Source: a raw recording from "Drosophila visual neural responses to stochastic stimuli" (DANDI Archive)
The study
The authors image motion-detection neurons in the optic lobe of living Drosophila viewing visual stimuli. They manipulate single cell types, mainly through ion channel expression, to ask how input timing relates to the speed tuning of direction-selective T4 (light-edge) and T5 (dark-edge) cells. T4 receives excitation from Mi1 and Tm3 and inhibition from Mi4 and CT1.

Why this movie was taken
It is one of many recordings from flies with different manipulations, not chosen for what it shows. This female expresses GCaMP6f (brighter when calcium rises) in T4 and T5; Mi4 synapses are blocked by tetanus toxin. Left: fluorescence. Right: dF/F against each pixel's 25th percentile in this clip, black -36.3% to white +342.1%. The clip covers 0 to 59.69 s, 195 frames of 4 averaged raw frames (about 0.31 s each), the first 780 of 12762; timing assumes 13 Hz (the series header says 3 Hz, taken to be an error). Stimulus identity and times, and scale, are not stored. Frames appear already motion-corrected, so black margins and jumps can occur; two raw frames were moved back. Stripes or uniform flicker are probably stray stimulus light. Smoothing is 1 px; contrast is fixed; bleaching is uncorrected; orientation may be rotated or mirrored. No control is shown.

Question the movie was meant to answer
Does T4/T5 calcium signal change during visual stimulation when Mi4 output is blocked, and if so where and when?

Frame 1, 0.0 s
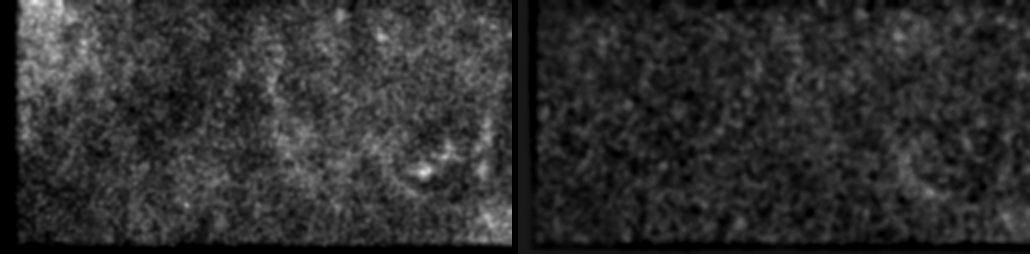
T4 and T5 neurons, the fly's first direction-selective cells for light and dark edges respectively, show only a low, diffuse calcium signal in this opening frame. T4 dendrites in the medulla combine excitation from Mi1 and Tm3 with inhibition from Mi4 and CT1, arriving at offset positions and times. T5 does a similar computation in the lobula with other inputs. Both send axons to the lobula plate, where each of four layers carries one preferred direction.

Here tetanus toxin cleaves synaptobrevin in Mi4, so T4 should lose the GABA that Mi4 normally releases. CT1 and C3, which contact the same side of the T4 dendrite, should still inhibit it [PMC7069908]. T5 does not depend directly on Mi4. The recording asks whether, where and when GCaMP6f in these cells still reports calcium rises during visual stimulation.

Resting GCaMP6f fluorescence is dim and patchy, with stronger signal in one corner of the neuropil and in a few puncta beside a small signal-poor pocket, probably neurites or terminals bordering a cell body, trachea or unlabelled tissue. The dF/F map has no bright site, but it averages about 20% above each pixel's reference, so this is not a true baseline. A faint arc near those puncta could be mild activity or slight movement. No layers can be assigned yet, and T4 cannot be separated from T5.

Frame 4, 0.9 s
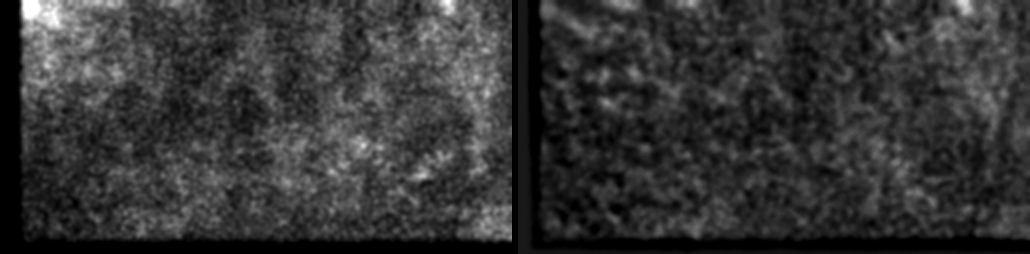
The T4 and T5 population begins a weak calcium rise, although the brain is also moving, so the two are mixed. The typical dF/F across the neuropil climbs from about 20% to 29% by 0.9 s. The rise is strongest in a diffuse patch on the side away from the bright corner, which goes from about 27% to 66%. A rise over several hundred milliseconds that spreads across many fine processes would fit GCaMP6f summing activity in many neighbouring T4/T5 cells. Other flies of this series, with Mi4 or Mi1 manipulated, brighten within the same second of their recordings. A visual event shared by all of them therefore probably drives it.

Meanwhile the puncta beside the signal-poor pocket dim and change shape as the tissue shifts, most strongly at 0.6 s, which suggests that different neurites are entering focus rather than that calcium is falling. The bright spots at the upper edge are doubtful too, because motion correction moves tissue in and out of view there. The early arc has not persisted, which favours movement or noise. Nothing here shows an effect of blocking Mi4.

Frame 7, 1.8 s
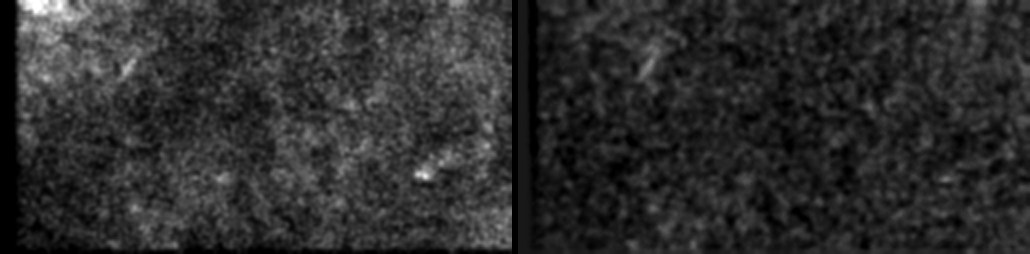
The T4/T5 population signal is sinking back toward baseline. The diffuse dF/F rise in the neuropil away from the bright corner weakens at 1.2 s and is nearly gone by 1.8 s. A decline over under a second fits calcium being cleared from many fine processes plus GCaMP6f's own slow decay. The tissue is still shifting, however, so the earlier "weak calcium rise" may have been partly a focus change that has now reversed.

One local feature runs against this trend. Near the bright corner, a neurite or small bundle brightens at 1.2 s as a soft patch, then persists and narrows into a thin oblique process by 1.8 s. It could be a local calcium rise, but the sharpening suggests that a process is coming into focus. A weaker patch near the opposite edge lasts only about two frames.

The puncta beside the signal-poor pocket stay bright with little dF/F, so they are probably neurites with high resting fluorescence rather than strongly responding ones.

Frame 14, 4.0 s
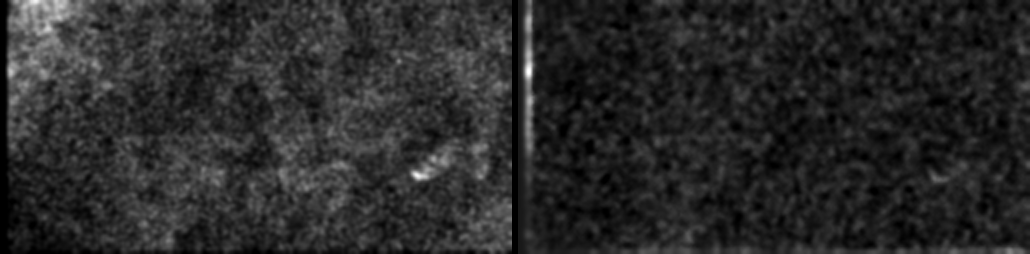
The T4 and T5 neurites settle near calcium baseline, with the typical dF/F down to a few per cent and no response sustained over these two seconds. The oblique process near the bright corner fades to a soft trace by 2.2 s and is lost by 2.5 s. GCaMP6f can fall that fast, but the tissue shifts in the same frames, so a neurite passing through focus is the likelier explanation. The bright dF/F line along one margin from 3.1 s is tissue entering a previously blank strip, not a calcium rise.

The neurites beside the signal-poor pocket now look like a longer, slightly curved bundle. Their dF/F is only a thin crescent along one side, as expected if a bright structure moves slightly.

Loss of Mi4 output produces no visible runaway activity here. Most other flies of the series, including ones whose Mi1 or Mi4 was altered differently, also fall to a low level in these seconds. A lull in effective visual drive is therefore the simplest cause of the quiet; inhibition left intact, such as CT1's, may contribute. A steadily raised resting level would be hidden, because each pixel is compared with its own baseline.

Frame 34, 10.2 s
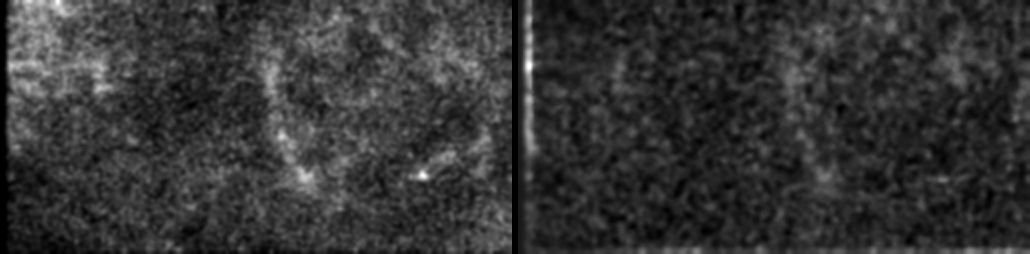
T4 or T5 neurites in a curved band probably have a calcium rise at the end of this interval, after a quiet stretch and a first field-wide change at 8.0 s. From 4 to 7.7 s the typical dF/F stays below about 10%. It then steps to about 19% at 8.0 s and sags to about 10%. The dimmest tissue rises too, so part of that step is probably stray stimulus light; some may be diffuse calcium.

The band runs through mid-neuropil. Its outline is just discernible at 9.2 s with almost no dF/F, reaches about 68% at 9.8 s and 83% at 10.2 s. Weaker patches near the bright corner and on the opposite side rise with it. A continuous strip would fit many neighbouring columnar cells driven together, with their dendrites or terminals stacked in one layer, although its identity cannot be read here.

Focus is a rival explanation, because the bundle beside the signal-poor pocket has thinned by about 9 s. However, its punctum changes little from 9.2 to 10.2 s. Other flies also show local T4/T5 activity starting between about 8 and 12 s, which favours visual drive. These cells can thus probably still respond with Mi4 blocked, but T5 could account for it.

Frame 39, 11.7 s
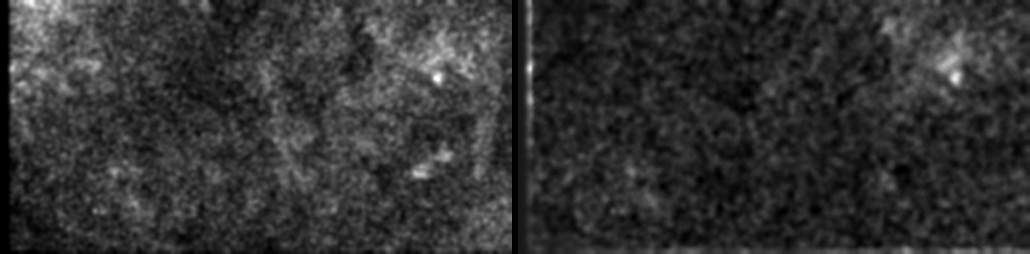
A small group of T4 or T5 neurites on the side away from the bright corner now gives the strongest candidate response so far, while the curved band falls back. Those neurites showed a weak patch at 10.2 s and a thin streak at 10.5 s. By 10.8 s they form a bright punctum with a diffuse halo, and the region around them holds at about 80 to 95% dF/F to 11.7 s. A fast onset held for about a second would suit calcium entering a few dendrites or terminals under continuing drive, with GCaMP6f summing it. In other flies of the series, local T4/T5 patches also light up in these seconds, so a common visual stimulus is the likely trigger.

The band drops from about 83% to 46% at 10.5 s and 24% at 10.8 s, a stepwise halving that GCaMP6f decay could give. A faint outline remains. The punctum keeps changing shape and the bundle beside the signal-poor pocket lengthens and then breaks into puncta, so shifting focus adds to both changes. Activity passing from the band to this group could mean a stimulus crossing neighbouring columns, but that is a guess. Some T4 or T5 neurites probably remain responsive with Mi4 blocked.

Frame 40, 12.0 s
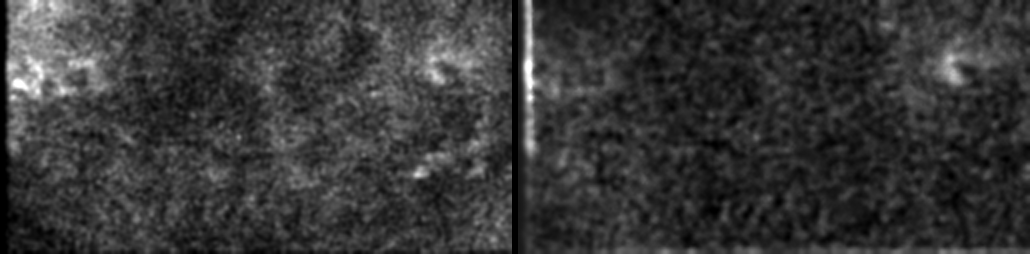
A second group of T4 or T5 neurites, at the edge of the bright corner, now begins to respond while the first group holds its signal. Average dF/F over the corner edge jumps from about 10% to 50% within this third of a second, as a lobed cluster sharpens there. The typical level across the neuropil also edges up, from about 17% to 23%. A rise at a new site with little loss at the old one would fit visual drive reaching further columns, each with its own T4 and T5 cells.

Movement still contributes. The lobed cluster gains detail as well as brightness, the mid-neuropil band blurs, the far-margin process is lost and the bundle beside the signal-poor pocket dims. The intense margin line is tissue entering a nearly blank strip. The first group keeps a high dF/F, but its punctum becomes a hook around a darker gap and much of its halo fades. Calcium may be falling in surrounding fine processes, or the reshaped core may reflect focus.

The rise fits activity that persists without Mi4 output, but it does not show what losing Mi4 changes, because nothing here says how an intact fly would respond.

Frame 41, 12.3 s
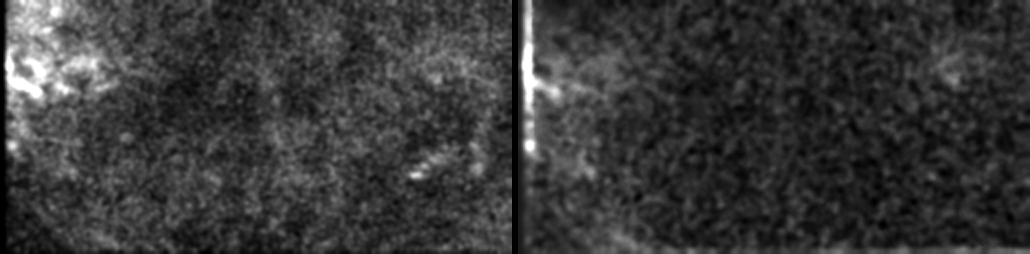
The T4 or T5 neurites of the bright corner take over as the most active site, while the first responding group falls. The corner edge rises to about 84% dF/F on average, with a short bright branch, diffuse haze around it, and a faint arc reaching the lower margin. Because the haze lies well inside the margin, tissue entering the blank strip cannot explain it all. A spread-out rise fits calcium increasing in many fine processes together.

The first group drops from about 87% to 53% in both its hook and its halo. Above the surrounding level that is roughly a halving in 0.3 s, a rate GCaMP6f decay could produce, although its earlier change of shape leaves room for loss of focus. The bundle beside the signal-poor pocket sharpens again with almost no dF/F, as refocusing would produce.

Opposite changes at the two ends do not mean that there is no shared response. T4 and T5 cells are arranged as a map of the eye, so a moving or changing pattern should activate different columns in turn. That order is a guess here. Other flies of the series are also active in these seconds with other inputs altered, so the sequence says nothing specific about Mi4.

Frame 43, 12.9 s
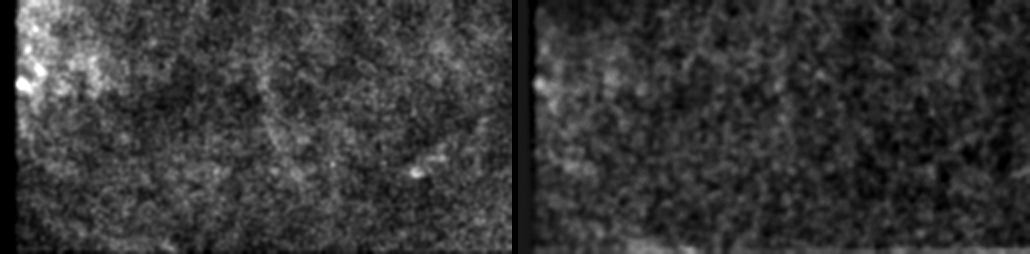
The T4 and T5 neurites of the bright corner reach their peak and start to decline, while a weak, diffuse rise spreads across the whole neuropil. The corner edge averages about 91% dF/F at 12.6 s and 66% at 12.9 s. Its short branch shrinks to a punctum, and the bright cluster breaks up at the same time. GCaMP6f decay could account for that fall, with some loss of focus. The signal stays raised at 12.6 s although the margin strip beside it recedes, so it was not only an edge effect.

The typical dF/F meanwhile climbs to about 29%, the highest since the first second, so the cells are not back at baseline. The dimmest tissue brightens as well, which means part of this common rise is probably stray stimulus light. Brighter neuropil gains more than dim neuropil, which leaves room for calcium in many out-of-focus T4/T5 processes.

The earlier group on the opposite side is now near the surrounding level. Beside the signal-poor pocket, one punctum stays bright with little dF/F while its neighbouring process fades, again suggesting high resting fluorescence and a shifting plane. The mid-neuropil band's outline faintly returns.

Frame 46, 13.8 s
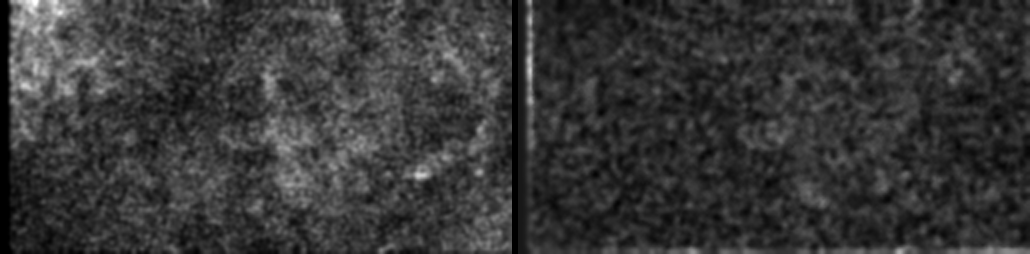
The T4 and T5 population holds a broad, weak rise rather than resting at baseline. Typical dF/F is about 28 to 32% across the field through 13.8 s, and the dimmest tissue shares part of it, as stray stimulus light would. Above that common level, the mid-neuropil band rises from about 21% at 12.9 s to 48 to 53% from 13.2 s onward and patches near it brighten at 13.8 s. Several fine structures rising together fits many columns driven at once. Other flies of the series also peak between about 12 and 14 s.

The band sharpens into a thin, curved process at 13.5 s and blurs by 13.8 s, while its dF/F hardly changes. A signal that outlasts the sharpness suggests calcium, not focus alone, although it is weaker than the arc at 10.2 s.

In the bright corner, the short branch's punctum is lost by 13.5 s and the corner falls from about 50% to 30% by 13.8 s, so that response is ending. The dF/F line growing along the margin is tissue entering a mostly blank strip. The bundle beside the signal-poor pocket persists without a clear rise of its own. With Mi4 blocked, T4/T5 tissue probably still answers the stimulus, but T4 and T5 cannot be separated.

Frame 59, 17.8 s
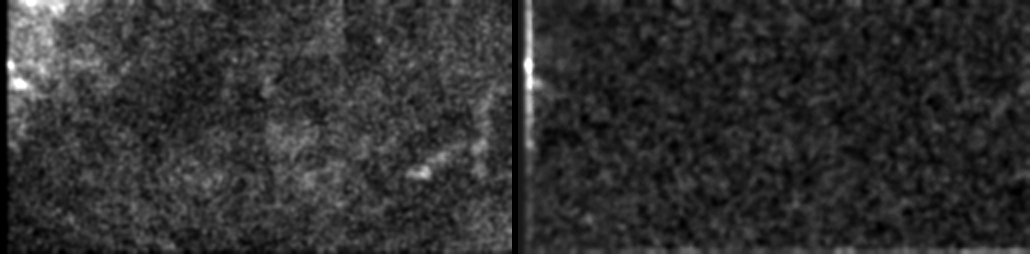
The T4 and T5 neurites let their calcium fall over about two seconds and then become quiet. Typical dF/F declines from about 26% at 14.2 s to 20% by 15.1 s and about 14% at 17.8 s. What remains late in this stretch is shared by the dimmest tissue, so it is probably stray stimulus light rather than calcium.

Until about 15 s the mid-neuropil is still active. The band keeps roughly 50% dF/F to 14.5 s, and a patch between it and the bundle beside the signal-poor pocket reaches nearly 50% at 14.5 to 14.8 s before fading. The slow, graded loss over several fine processes fits calcium clearance better than a sudden change of focus.

At the outer edge of the bright corner, puncta brighten at 15.7 to 16.0 s with a short inward stub that is weak by 16.6 s and returns by 17.2 s. Their dF/F lies mostly in the poorly sampled margin, so sideways movement of bright neurites is the likelier cause.

The bundle holds nearly the same bent shape from about 16 s, so the later quiet probably reflects little calcium entry. Lit tissue with little local activity could mean a visual scene that has stopped changing effectively for these cells, but that is a guess.

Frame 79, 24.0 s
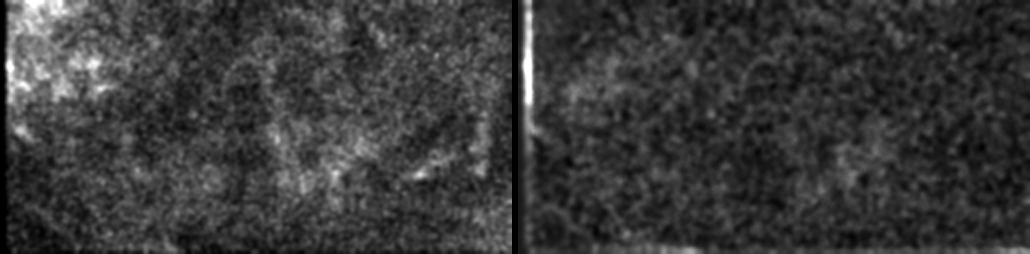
The T4 and T5 neurites stay quiet for about five seconds, then begin a rise in the bright corner that spreads suddenly across the neuropil at 24.0 s. Typical dF/F holds near 16% to 21 s, mostly a level the dimmest tissue shares, and eases to about 10%. The inner corner puncta rise first, from about 15% at 22.8 s to 45% at 23.4 s and 60% at 24.0 s. In the last frame the whole field jumps from about 13% to 30%, with an extra diffuse patch between the curved band and the bundle beside the signal-poor pocket.

The dimmest tissue jumps too, so a brief increase in stray stimulus light probably makes up part of that step. The corner and the mid-neuropil patch rise well above it, which fits calcium in many fine processes. Other flies of the series also brighten between about 23 and 26 s, so shared visual drive is likely.

The bundle keeps its bent shape and position, which argues against a large displacement. It sharpens slightly as a faint arch and fine corner processes emerge, so a small focus change could contribute. The rise occurs despite Mi4 block, but T5 alone could explain it.

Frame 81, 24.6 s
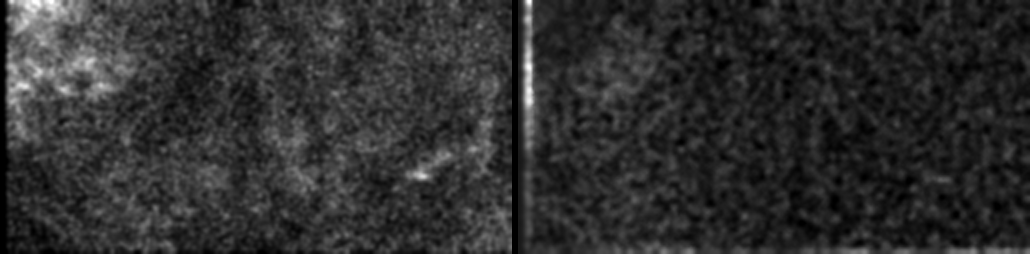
The T4 and T5 neurites lose most of the 24.0 s rise within two frames, and the bright corner fades more slowly than the rest. Typical dF/F falls from about 30% to 19% at 24.3 s and 11% at 24.6 s. The mid-neuropil patch drops from nearly 50% to the surrounding level at 24.3 s. Part of this single-frame peak was shared by the dimmest tissue and was probably a flash of stray stimulus light. A short calcium transient could end almost as fast in GCaMP6f. The faint arch and fine corner processes fade as well, so a small focus change may be included.

The inner corner puncta, which had risen before the flash, fall to about 33% at 24.3 s and hold near 40% at 24.6 s as they sharpen. Different time courses at the two sites do not exclude shared drive, because separate columns can see a stimulus at different moments. Other flies of the series keep raised T4/T5 signals for a second or more here.

The bundle beside the signal-poor pocket stays in place and brightens slightly, with only a tiny dF/F streak along one edge. The response, if real, is brief in this plane, and it cannot show what Mi4 normally contributes.

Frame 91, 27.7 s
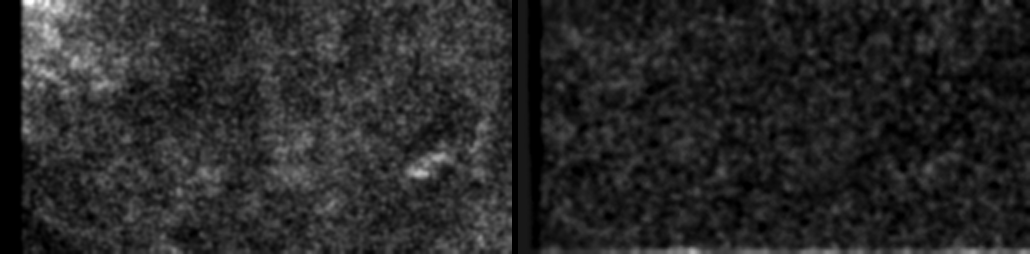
The T4 and T5 neurites return to a low calcium level and stay there, with weak activity limited mainly to the bright corner. Typical dF/F sits at about 4 to 7%, apart from a small field-wide bump to about 13% at 27.1 s that the dimmest tissue shares. The inner corner puncta are at baseline by 25.5 s, return to about 37% at 26.8 to 27.1 s as they sharpen, and fall to about 19% by 27.7 s as they blur. Because the signal follows sharpness, these neurites are probably moving in and out of focus, although small calcium transients in a few of them are not excluded.

The tissue also shifts sideways at the end, leaving a wider blank margin, so the loss of the outermost neurites there says nothing about calcium. The bundle beside the signal-poor pocket keeps its place and brightens at one end at 26.2 s without a clear dF/F rise, which again fits high resting fluorescence.

Most other flies of the series are also declining in these seconds, so the quiet probably reflects weaker visual drive more than anything specific to Mi4 block.

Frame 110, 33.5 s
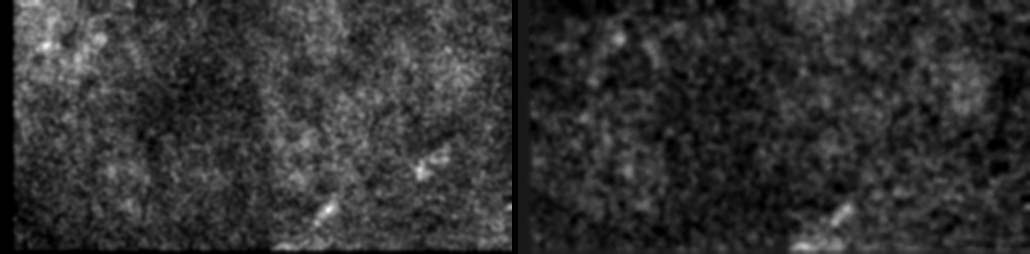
The T4 and T5 neurites stay at their quietest level for about five seconds, then many of them probably begin responding between 32.6 and 33.5 s while the brain also moves abruptly. Typical dF/F is near zero by 32.3 s and climbs frame by frame to about 22% at 33.5 s. The group on the side away from the bright corner, active at 10.8 to 12.0 s, rises again from about 2% to 54%. Other flies of the series start strong local T4/T5 activity in the same seconds, some with bright axon-like processes. Shared visual drive is therefore likely; the dimmest tissue brightens as well, so stray stimulus light adds a little.

Movement is real too. At 33.5 s the upright process beside the signal-poor pocket is lost and its neighbouring bundle shortens, changes that calcium alone would not readily produce. An oblique process near the lower margin appears with a strong dF/F streak, either a neurite filling with calcium or one brought into focus. The bright corner dims overall yet resolves into puncta with raised dF/F. A visually triggered movement by the fly could couple the two.

These T4/T5 cells thus probably respond again without Mi4 output, with T5 a possible source.

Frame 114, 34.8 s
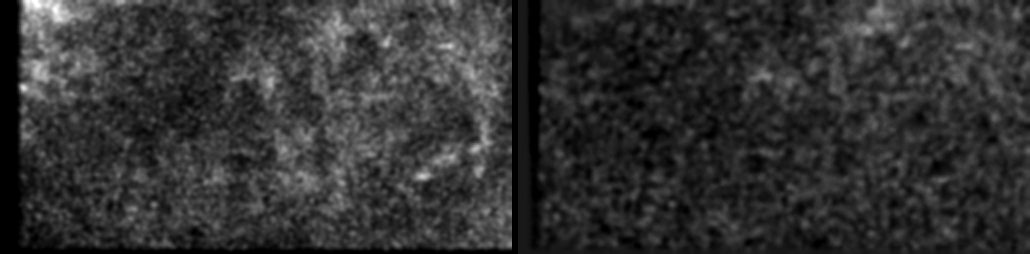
The T4 and T5 population stays active while the brain settles back toward its earlier focal plane. Typical dF/F dips only from about 22% to 14% at 34.5 s, then rises again to 22% at 34.8 s. The group on the side away from the bright corner weakens to about 32% at 34.2 s and returns to 57%. The diffuse patches of 33.5 s therefore fade partly, but the response as a whole persists. Strong activity in other flies of the series at the same time supports visual drive.

The oblique process near the lower margin shrinks to a punctum and disappears over these frames, and the upright process beside the bundle returns by 34.8 s with little dF/F. A returning plane explains these two structures best, although falling calcium could also dim the oblique one.

By 34.8 s, an arch of fine processes in mid-neuropil sharpens with a weak dF/F trace first hinted at 34.5 s, and a soft patch near the upper edge rises from about 27% to 71%. The upper patch gains far more than its surroundings, so calcium entering a new set of neurites is likelier there than refocusing alone. Mi4 block does not prevent this, but which cell type responds is unknown.

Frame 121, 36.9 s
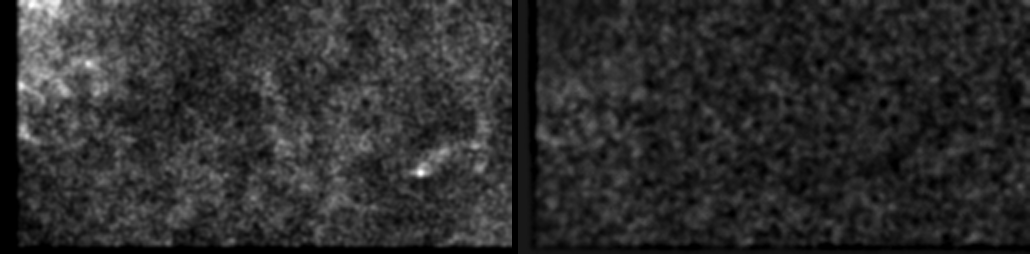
T4 or T5 neurites near the upper edge have one of the clearest calcium rises so far, lasting about a second and a half within a broader response. The patch there reaches about 90% dF/F at 35.1 s, forming an arc around a dark gap, probably a cell body or trachea. It then falls step by step to 65% at 35.7 s, 31% at 36.3 s and the surrounding level by 36.6 s, a gradual fall compatible with calcium clearance and GCaMP6f decay. The group away from the bright corner follows a similar course, near 59% to 35.4 s and 19% by 36.3 s. Two regions rising and falling together fit shared visual drive, and other flies of the series peak in the same seconds.

Movement overlaps it: the upright process beside the bundle is lost at 35.4 s and returns by 36.3 s. But the patch is present both with and without that process, and the gap remains discernible at 36.6 s without raised dF/F around it. This favours calcium over refocusing.

Bright-corner neurites blur, then sharpen into fine processes by 36.9 s with only moderate dF/F, probably mostly refocusing. The response survives Mi4 block, but T5 could produce it independently.

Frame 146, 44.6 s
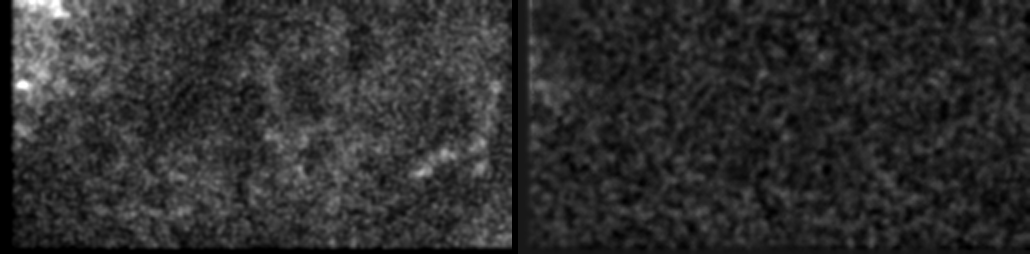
The T4 and T5 neurites show little local activity across most of the neuropil for almost eight seconds, although the field does not fall to its earlier lowest level. Typical dF/F stays at about 11 to 20%, and the dimmest tissue shares it. In another fly of the series, an area without labelled tissue is also bright through these seconds, so stray stimulus light is the probable cause. A lit but locally quiet neuropil suggests that the visual scene is giving these motion detectors little effective drive.

Only the bright corner varies. It is raised to about 30 to 40% up to 37.8 s, returns to the surrounding level, then climbs again from 42.2 s to about 49% at 42.8 s. An inner punctum is strongest at 42.5 to 42.8 s; by 43.4 s the brightest signal is an outer neurite at the poorly sampled margin. By 44.6 s the inner one has faded.

Separate time courses could reflect calcium rising in individual processes. The bundle beside the signal-poor pocket and its upright neighbour hold their places with almost no dF/F, which argues against a large focus change everywhere. A small local tilt is still possible, as tissue edges into the blank margin. Nothing here can be assigned to Mi4 block.

